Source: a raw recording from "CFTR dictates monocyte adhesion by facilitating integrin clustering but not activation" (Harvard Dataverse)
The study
The authors ask how the chloride channel CFTR, mutated in cystic fibrosis, affects monocyte adhesion and integrins. Monocytes were filmed under flow on three experiment days, with or without the chemokine CCL2 and with 0, 10 or 50 µM CFTR inhibitor.

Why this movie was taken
It is one recording of that collection, from 15 September 2022, with no CCL2 (inferred from the folder label) and no inhibitor. 'Rolling' is the assay name, not a description of each cell. The sheets label the run '5P10I'; the paper describes a chamber coated with P-selectin and ICAM-1. Monocyte source for this assay, shear stress and time since perfusion began are not recorded. Single field, greyscale transmitted light with DIC-like relief; nothing is fluorescent, so integrins cannot be seen. Dark bands at top or bottom appear to be channel walls. Flow runs right to left (inferred). 512 x 512 px, about 0.97 µm per pixel (inferred); 200 frames, 0.3 s apart, 0 to 59.7 s, every third raw frame, no registration or shading correction. No event during the movie is recorded.

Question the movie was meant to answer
Without chemokine or inhibitor, how do monocytes move on the coated surface under flow, and do individual cells differ in speed, stopping or detachment?

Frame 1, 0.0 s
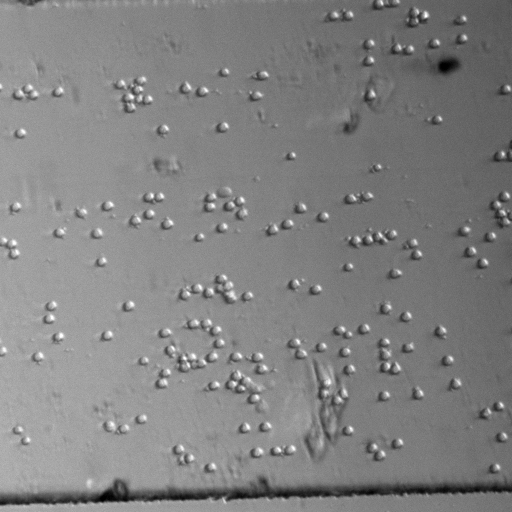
Monocytes are held on a wall coated, according to the paper, with P-selectin and ICAM-1, a stripped-down stand-in for inflamed endothelium. In other work, PSGL-1 on leukocyte microvilli forms fast, short-lived bonds with P-selectin; flow breaks bonds at the rear while new ones form in front, so the cell rolls. ICAM-1 binds the β2 integrins LFA-1 and Mac-1, which hold firmly only once activated. CCL2, acting through CCR2, normally supplies much of that inside-out signal. Here it is absent and CFTR is not inhibited, so this is a baseline: how far selectin, perhaps with modest integrin priming through PSGL-1, slows or stops cells by itself.

Well over a hundred cells are already at the surface, so capture began before filming. Nearly all are compact and round, about 11 µm across, without the flattened outline of spread or crawling monocytes. That fits rolling or recent arrest, and one frame cannot separate them. Many cells sit in short strings and clusters, which may reflect secondary capture, where adherent cells help catch passing ones, or clumping before entry. The much smaller particles beside some cells could be platelets or fragments. Displacement over the next seconds will show which cells are rolling and which are held.

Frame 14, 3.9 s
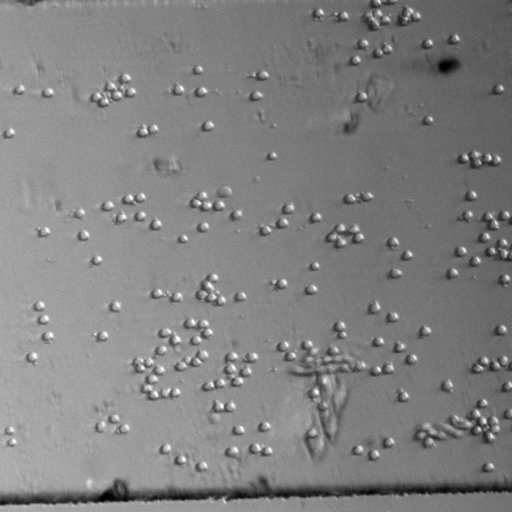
Most monocytes are rolling, and a minority are held. All net movement is leftward, confirming the flow direction. Isolated cells typically travel 5–13 µm in 3.9 s, about 1–3 µm/s, and a few reach 6–8 µm/s. Smooth, slow travel by still-round cells fits P-selectin bonds being broken and replaced. Rolling neighbours pass within the same field as several cells that barely move, so adhesion differs from cell to cell. The held ones may have more bonds or some primed β2 integrin binding ICAM-1, but four seconds cannot establish firm arrest.

Groups reshape as they travel: a short string in mid-channel folds into a ring as rear cells catch slower leaders. Near the lower wall, incoming cells gather around an adherent pair, which supports secondary capture. The most violent event is a packed clump of some twenty monocytes that enters at 2.4 s and lurches downstream to the scratch-like surface mark, averaging roughly 160 µm/s from 3.0 to 3.6 s. Its cells are sharp at 3.0 and 3.6 s but smeared in between, so it probably grips and slips by turns. Most rolling cells near its path stay attached.

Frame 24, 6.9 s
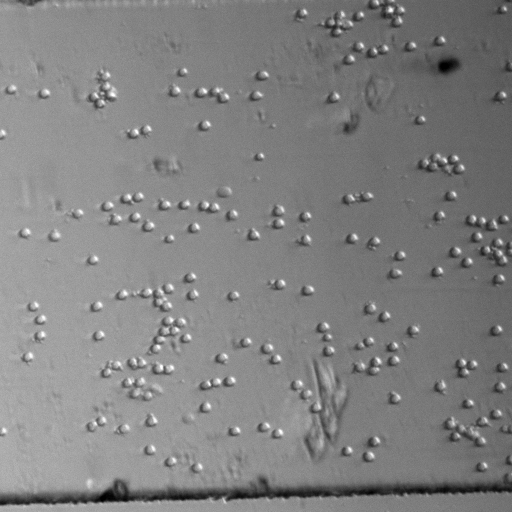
Linked monocytes now move by slip, tumble and catch, while many single cells roll slowly. The large packed clump crosses the mid-field between 3.9 and 4.2 s at several hundred µm/s, piles onto a lower-channel raft and is gone by 4.5 s. The raft stays, its front only some 15 µm farther on, so wall-bound cells can outlast a collision. Six or so cells in the mid-channel ring collapse into a compact, rolling mass and leave their position between 5.4 and 6.0 s; about two cells remain nearby. Another multicell string farther upstream balls up and strings out again, covering about 38 µm in uneven bursts. A clump exposes more area to flow, while only cells touching the wall bear the load, so its few bonds probably fail together and re-form as it turns.

Cells also leave the lower strings, whereas several singles and one pair scarcely shift for the full 6.9 s, so the held fraction persists without added CCL2. One upper-channel single joins it: after rolling at about 3 µm/s it comes almost to rest near 4.8 s, with no cell in its path. Two fast arrivals slow against another such cell, again supporting capture or obstruction by neighbours.

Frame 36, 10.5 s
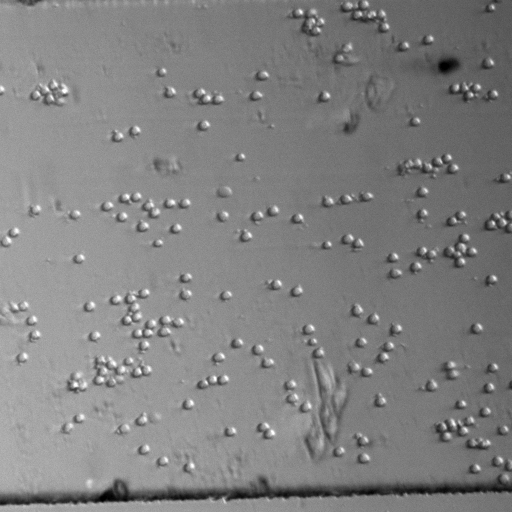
Monocytes are exchanging between groups: bonds fail at a group's edge while newcomers collect behind slower cells. A trio just upstream of the scratch-like surface mark lines up along the flow and loses its leading cell between 9.3 and 9.9 s, while the other two stay nearly in place. Farther upstream, a crowd compacts, then a pair breaks from it, advances about 20 µm in 0.6 s and slows again. Such brief jumps suggest that bonds failed and re-formed without escape into the bulk flow.

One multicell clump near the upper channel travels about 50 µm, roughly 14 µm/s, as its members rearrange, whereas many singles still move at 1–5 µm/s. This strengthens the idea that a clump gathers more drag than its few wall contacts can resist. In the lower channel, loose strings merge into a larger cluster. Two upper-channel singles hardly move, so some cells remain held without added CCL2; selectin alone or primed β2 integrin could explain this.

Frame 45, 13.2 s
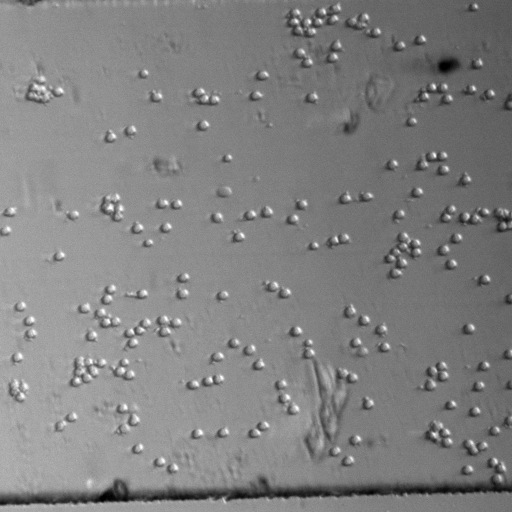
Slow monocytes are now gathering faster neighbours, and the packed groups run. In mid-channel a loose group draws together behind leaders that barely advance, becoming a tight clump by 13.2 s. A similar clump near the lower left has already run, covering about 55 µm (roughly 20 µm/s), while many single cells still roll at 2–6 µm/s. This fits shared drag on few wall contacts, though bond loads cannot be seen.

Farther upstream, about three cells appear to leave a six-cell crowd, cross some 45 µm by 12.0 s and join slower cells ahead; the three left behind keep rolling at about 3 µm/s. In the lower channel, a fast arrival stops against a pair within 0.3 s, and the trio then creeps on together. Contact with neighbours therefore brakes slipping cells, through adhesion or simple obstruction. Three upper-channel singles stay in place, extending the evidence for a held minority without CCL2, but not showing integrin activation.

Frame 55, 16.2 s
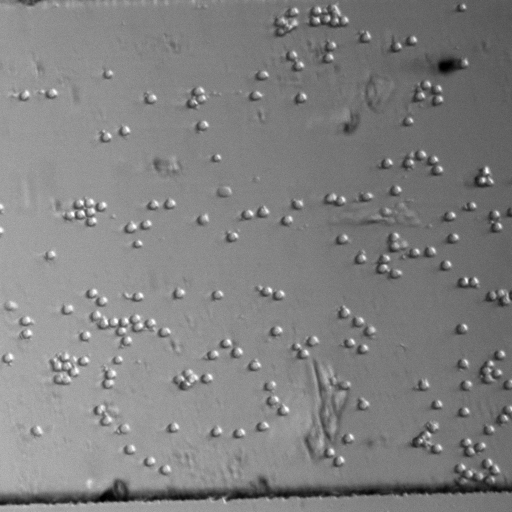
Two opposite outcomes of clumping now appear: one packed group breaks away, while another spreads and brakes. In the upstream mid-channel, rear monocytes pile onto leaders that scarcely advance until 15.3 s. About ten cells then lurch forward at roughly 80 µm/s and smear as they go, leaving a few singles behind. This looks like near-simultaneous bond failure once drag exceeds what the wall contacts can hold.

The clump downstream runs about 24 µm in 0.9 s, then opens into a loose, single-layer raft and slows to around 2 µm/s. Flattening probably puts more cells on the P-selectin surface, sharing the load. This refines the earlier idea: the proportion of cells touching the wall, rather than group size alone, may set speed.

Two members of a mid-channel trio leave by 13.8 s while the third keeps rolling. The same three upper-channel singles remain held, now through 16.2 s, still without distinguishing durable selectin bonds from integrin-mediated arrest.

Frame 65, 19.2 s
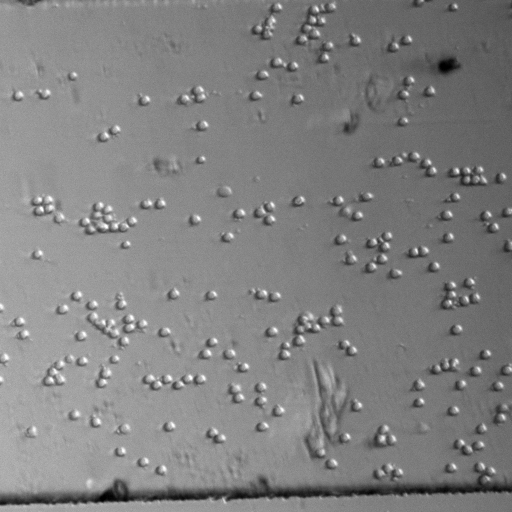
The loose monocytes from the upstream mid-channel have been caught again: slow rollers act as brakes for cells slipping in flow. The smeared group covers about 170 µm between 16.2 and 16.8 s, near 280 µm/s, so the earlier 80 µm/s applied only to its start. By 17.1 s it has piled against slow singles, and by 19.2 s about ten cells form a raft. The raft just downstream has meanwhile shrunk to about five cells, so flattening slows a group without securing all its members.

Two more arrests fit this. Four cells entering upstream stop beside a pair by 17.1 s, and the six then creep at about 4 µm/s. Another four lodge ahead of the trio near the scratch between 17.7 and 18.3 s. Fresh P-selectin bonds, cell–cell contact or simple blockage could each contribute.

Two cells on the scratch let go around 18.6 s, so long residence there did not mean permanent arrest. The three upper-channel singles still hold.

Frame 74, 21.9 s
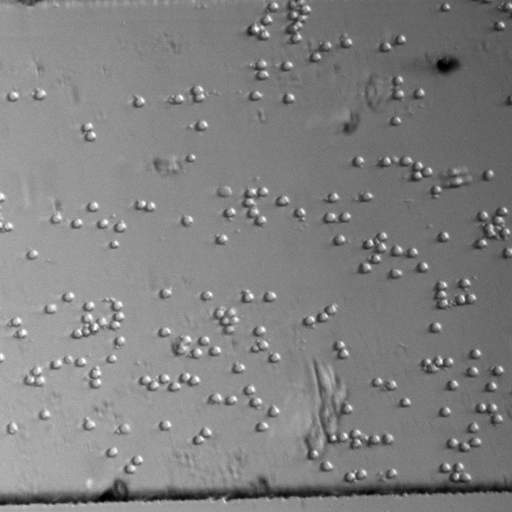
Monocyte rafts prove to be temporary, breaking up and being caught again within seconds. The raft of about ten downstream in mid-channel balls up at 19.8 s, runs into the small group ahead, and most of both leave the field by 21.6 s. Several singles stay behind, so spreading cells over the surface delays failure but does not prevent it.

The cluster just upstream of the scratch splits: a trio stays, while about six cells cover roughly 50 µm by 19.8 s, then slow to 10–20 µm/s as a tumbling ball. Below it, a smeared group stops against a slow trio by 21.0 s, with some cells overlapping. That favours cell–cell contact or obstruction as the immediate brake, since overlapping cells probably lack wall bonds. Upstream, another compact group of about seven smears away at 21.9 s.

Held singles in the upper, middle and lower channel do not move, so firm holding is scattered across the surface; its molecular basis remains unresolved.

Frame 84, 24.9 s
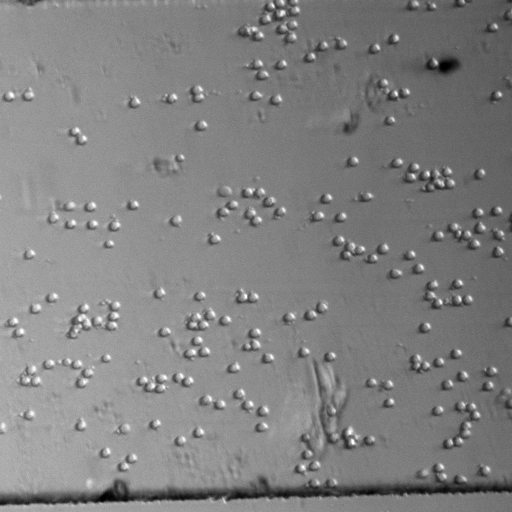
Slow and held monocytes keep acting as brakes in the chain of release and recapture. The group that smeared at 21.9 s stops behind a slow string by 22.5 s; together they form a raft of about nine creeping at roughly 3 µm/s. The string's leading cell then breaks free between 23.4 and 24.0 s, slips past the single ahead and escapes.

Just downstream, a crowd stacks up by 24.0 s, lurches, then strings out behind a single that has not moved. That favours a firmly held cell as the obstacle, though adhesion to it cannot be excluded.

The pair beside the scratch shows a clear single-cell step: its leader covers about 34 µm between 23.7 and 24.3 s, then slows to about 6 µm/s with no cell close ahead, consistent with bond failure and re-formation. Its partner keeps rolling slowly, so the two differ although they had been touching. Nearer the outlet, an overlapping cluster smears away at 24.3 s while three neighbours keep rolling, as expected if stacked cells lack wall bonds. Held singles persist at several channel heights.

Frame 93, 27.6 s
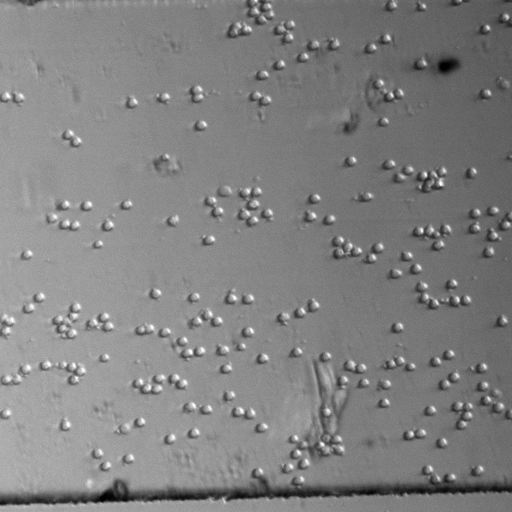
Some slipping monocytes now re-brake with no cell in their path, which points to the coated wall itself. A hooked string of seven in the lower upstream channel splits after 25.2 s: its leading pair jumps about 35 µm within 0.6 s, then slows to roughly 4 µm/s, with the next cell ahead still some 40 µm away. Obstruction cannot explain that stop; fresh bonds, probably P-selectin–PSGL-1, fit better. One cell trails behind and four stay rolling slowly, so bond failure spread through only part of the string.

Elsewhere neighbours still act as brakes. An overlapping trio reaches a slow cell on the scratch by 25.8 s; together with a follower they form a cluster of about six, the trio averaging only about 6 µm/s. Just above, a pair beside slow cells advances about 14 µm in 0.3 s and almost stops.

An upper-channel pair, the single just below it and a lower-channel single scarcely move, so holding without CCL2 persists, although it cannot be assigned to integrin.

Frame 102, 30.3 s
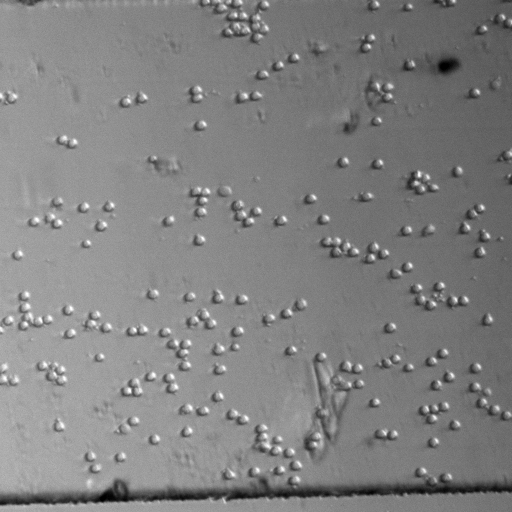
Monocyte clusters keep failing piecemeal and being caught again, the load passing from one small set of cells to the next. The cluster on the lower end of the scratch holds until 28.5 s, then lurches by 28.8 s. Its main part slips forward again after 29.4 s and settles as a curved chain near slow cells, while two cells stay behind on the scratch. Adhesion therefore differs even between touching neighbours.

In mid-channel, a pair leaves a loose ring, jumps roughly 30 µm by 28.2 s and brakes beside two slower cells. One of the pair comes to rest on a flat, low-relief body that has not moved since the start, so that body may have helped to stop it. All four then creep at about 3–6 µm/s, and the pair leaves the body behind. Farther upstream, a cell overlaps a slow raft at 30.0 s, and by 30.3 s an extra cell leads it. A newcomer probably tumbled over the raft and regained the wall, so overlap need not end in escape.

The upper-channel pair and the single below it remain held, more than 10 s beyond most neighbours' slips, still without added CCL2.

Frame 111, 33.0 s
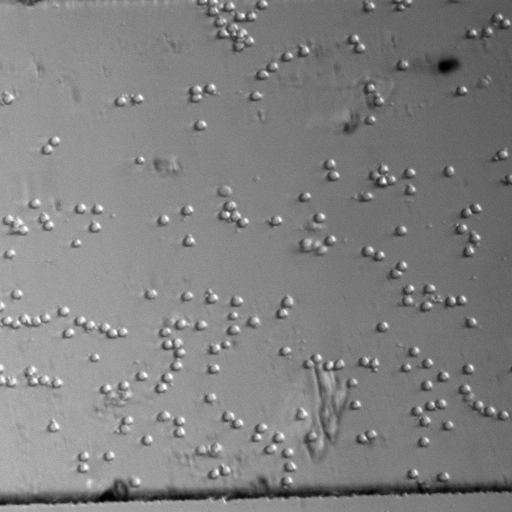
Monocyte groups continue to fail through too few wall bonds, and this interval shows both the wall and neighbours acting as brakes. In the upper channel, the leader of a pair slips about 20 µm between 30.3 and 31.8 s, half of it in the first 0.3 s, slows while still about 25 µm short of the held pair downstream, then creeps up to it; its partner never moves. That again favours fresh bonds to the coating, probably P-selectin–PSGL-1, as the first brake.

In mid-channel, a string's leading cell moves ahead and slows, and the cells behind ball up and collide with it by 32.4 s. The cluster is smearing by 33.0 s, with a pair left behind. Downstream, a group of four lines up along the flow; three are swept off at 32.4 s and probably rejoin slow cells near the outlet, over 100 µm away.

The held upper-channel pair and the single below it still do not move. Another single also stays in place as rollers queue behind it, so the held minority persists, its bonds unidentified.

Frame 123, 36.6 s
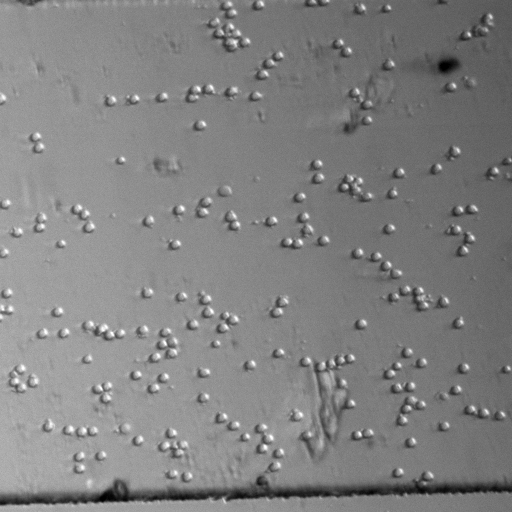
Single monocytes give the clearest evidence yet that the coated wall can recapture slipping cells. The leading cell on the upper scratch jumps about 50 µm between 33.0 and 33.6 s, stops with the next cell roughly 40 µm ahead, then rolls at only about 2 µm/s. Re-formed bonds, probably P-selectin–PSGL-1, explain this better than obstruction. A rear pair closes onto the remaining scratch cells by 35.4 s.

The smearing mid-channel cluster also brakes in open space: by 33.6 s four of its cells lie in a row along the flow. The row's front part slips another 20 µm or so by 34.8 s, pauses and is gone by 36.0 s, while the rear pair stays, so recapture is uneven even between neighbours.

Upstream, a small cluster swings around a held single and continues at about 5 µm/s. Once past, it is no longer blocked; wall bonds or tethering to that cell must slow it. The upper-channel pair barely shifts and the single below it remains held.

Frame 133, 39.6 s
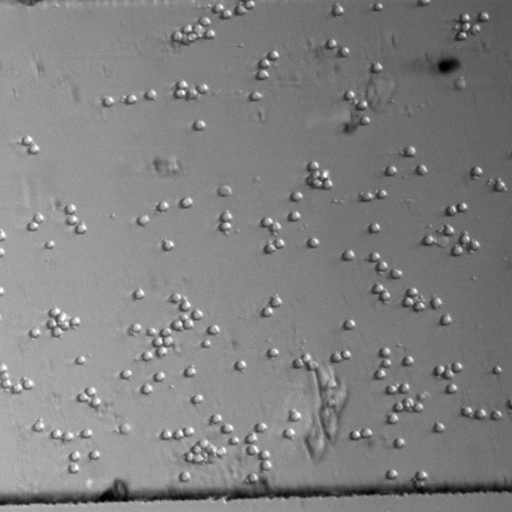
Monocytes holding the wall by themselves outlast the groups around them and keep collecting new arrivals. In the lower channel, a cluster of about five lets go by 37.2 s and the single just ahead of it goes too, yet a cell touching the cluster's edge stays, rolling at under 2 µm/s. A pair slips in by 38.1 s, covers roughly 40 µm and queues behind that cell by 39.0 s. Contact or blockage explains this stop better than fresh wall bonds alone.

Two other groups ball up, run and brake. A five-cell string folds and joins slow leaders near the outlet by 38.7 s, then creeps at about 4 µm/s. A mid-channel clump runs some 30 µm onto a slow pair, while its trailing cell stays put. A clump of about ten appears in the lower channel between 39.0 and 39.6 s; whether it is braking is not yet clear.

Long holding can also end. The stacked upper-channel pair, which had crept at only about 0.2 µm/s for many seconds, begins to roll at about 37.5 s and covers roughly 13 µm by 39.6 s, with no collision visible. Its hold was therefore reversible, closer to very slow rolling than to permanent arrest. The single below it keeps its place. Just upstream, the lower cell of an upper-channel trio and the single beneath it remain held.

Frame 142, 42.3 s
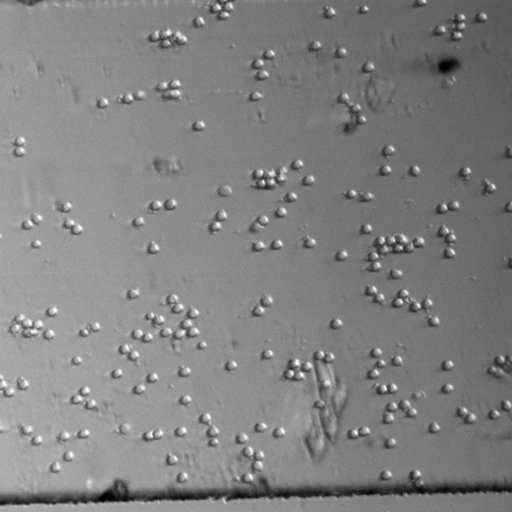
The braking seen in the lower channel was only temporary: the clump of about ten monocytes held until 40.8 s, slipped roughly 40 µm as a tight ball by 41.4 s and was largely swept off by 42.0 s. In mid-channel, a compact cluster smears at 40.8 s but is re-caught by 41.4 s as a two-row raft, with no cell directly in its path. Renewed wall bonds, probably P-selectin–PSGL-1, best explain that stop.

Upstream, newcomers pile onto a slow group. The clump advances about 25 µm between 41.4 and 42.0 s, then spreads and slows beside a cell that has scarcely moved; three cells remain behind. Near the scratch, two members of a trio travel close to 300 µm/s, then apparently join three slow cells as a cluster of five. Their third member stays behind, so adhesion again differs between neighbours.

The lower cell of the upper-channel trio and the single beneath it remain held, still without added CCL2.

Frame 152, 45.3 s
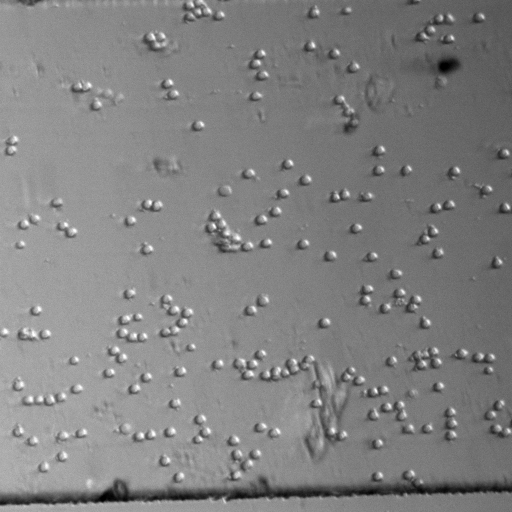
Wall contacts again catch slipping monocytes, but group arrests last only seconds. The two-row mid-channel raft slips once more, by roughly 20 µm, between 42.3 and 42.6 s, so its renewed wall bonds held for little over a second. Its front then lodges against the flat, low-relief body that never moves, inches past it, and is swept away at 44.4 s, leaving one cell. The second stop is thus as likely to be obstruction as new bonds. The clump upstream lurches at 43.8 s, runs roughly 110–130 µm/s, then piles against a slow pair by 45.3 s. Its overlapping, still-smearing members suggest neighbours, not secure wall bonds, are doing the braking; a few cells remain upstream.

A lower-channel pair jumps about 16 µm between 42.9 and 43.2 s and stops on the lower scratch, staying there for 2 s with no cell close ahead. Fresh bonds, probably P-selectin–PSGL-1, could explain this, but so could the altered surface. At the upper end, smeared arrivals pass at 44.7 s, and a chain forms just downstream by 45.3 s.

The lower cell of the upper-channel trio and the single beneath it remain held without added CCL2, bonds still unidentified.

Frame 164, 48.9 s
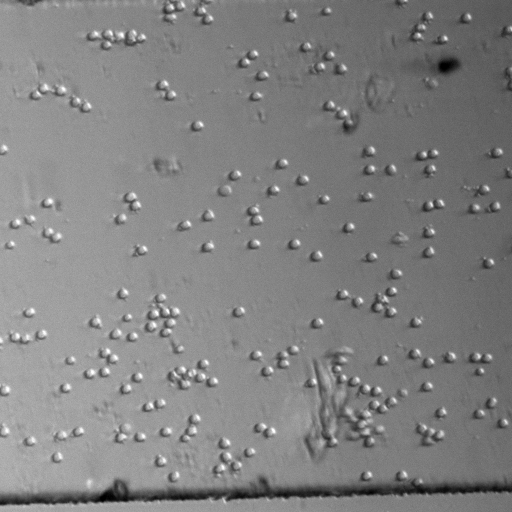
Neighbour braking proves weak this time: the mid-channel clump stacked against a slow pair at 45.3 s slips past, piles onto another pair downstream and is swept off by 47.7 s. That second pair stays, as does a cell from the upper edge of the first pile-up, still rolling at about 2 µm/s. This supports the earlier reading that the stacked monocytes lacked secure wall bonds.

The string downstream of the scratch splits: its front balls up by 47.1 s, runs about 30 µm in 0.6 s and later spreads near slow singles, while several rear cells stay. Upstream, a clump of roughly ten slows behind slow cells, then lurches against the scratch. A smaller group above it smears away at 48.9 s.

An upper-channel clump instead opens into a row along the flow and barely moves after 47.7 s, with open wall ahead. More cells probably share the load on P-selectin bonds. The two long-held upper-channel cells still do not move, without CCL2.

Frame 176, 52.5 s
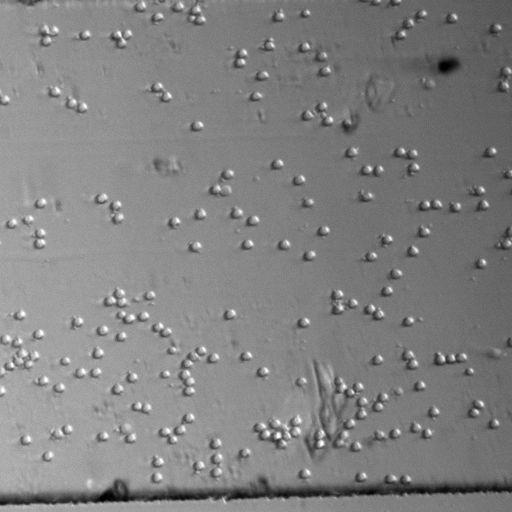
Monocyte clumps again gain and lose their grip piecemeal, and even a load-sharing row proves short-lived. The upper-channel row that barely moved at 48.9 s splits: its front half tumbles and smears at 50.7 s, is re-caught by 51.3 s, then sheds a leading trio by 52.5 s. The rear trio keeps creeping. Spreading along the wall therefore buys only a few seconds.

The clump against the scratch pauses, then passes over its lower end as a packed ball, covering about 25 µm from 50.1 to 50.7 s. It loosens and reaches a nearly stationary pair by 52.5 s, forming a raft of about a dozen, while two cells stay on the scratch. Loosening before contact suggests that new wall bonds contributed to braking, probably P-selectin–PSGL-1, with neighbours adding to it.

Downstream, a fast, smeared group runs onto another cluster at 49.2 s, apparently the one that left the scratch at 48.9 s. By 49.5 s the cluster's front is tearing away, and it piles up near the outlet with about four cells left behind. Impact or added drag probably helped break those bonds, although the order of events alone cannot prove it. The two long-held upper-channel cells still do not move, so a few adhesions last without CCL2, their bonds unidentified.

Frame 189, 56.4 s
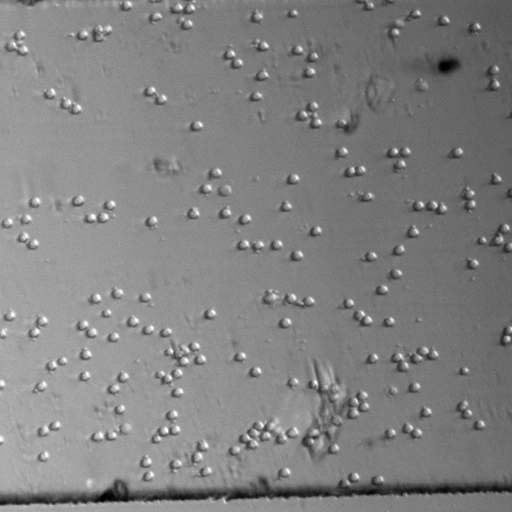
The large monocyte raft downstream of the scratch survives the whole interval by spreading. Its packed cells shift against one another around 53.7 s, then fan out into an oblique band and creep at roughly 3–4 µm/s as the band reaches a slow single ahead. This fits more cells gaining wall contact and sharing drag across P-selectin bonds, although a blurred cell overlapping its rear at 56.4 s shows it is still rearranging.

Just upstream of the scratch, a three-cell string closes on a slower pair; the resulting five cells stay together. In mid-channel, the front of a small group slips, and two cells are almost stationary after 55.2 s with open wall ahead, again favouring re-formed wall bonds. A blurred arrival then settles in front of them. Near the outlet, a crowd has left the field.

The two long-held upper-channel cells and several scattered singles remain in place without CCL2; whether selectin or integrin holds them cannot be seen.

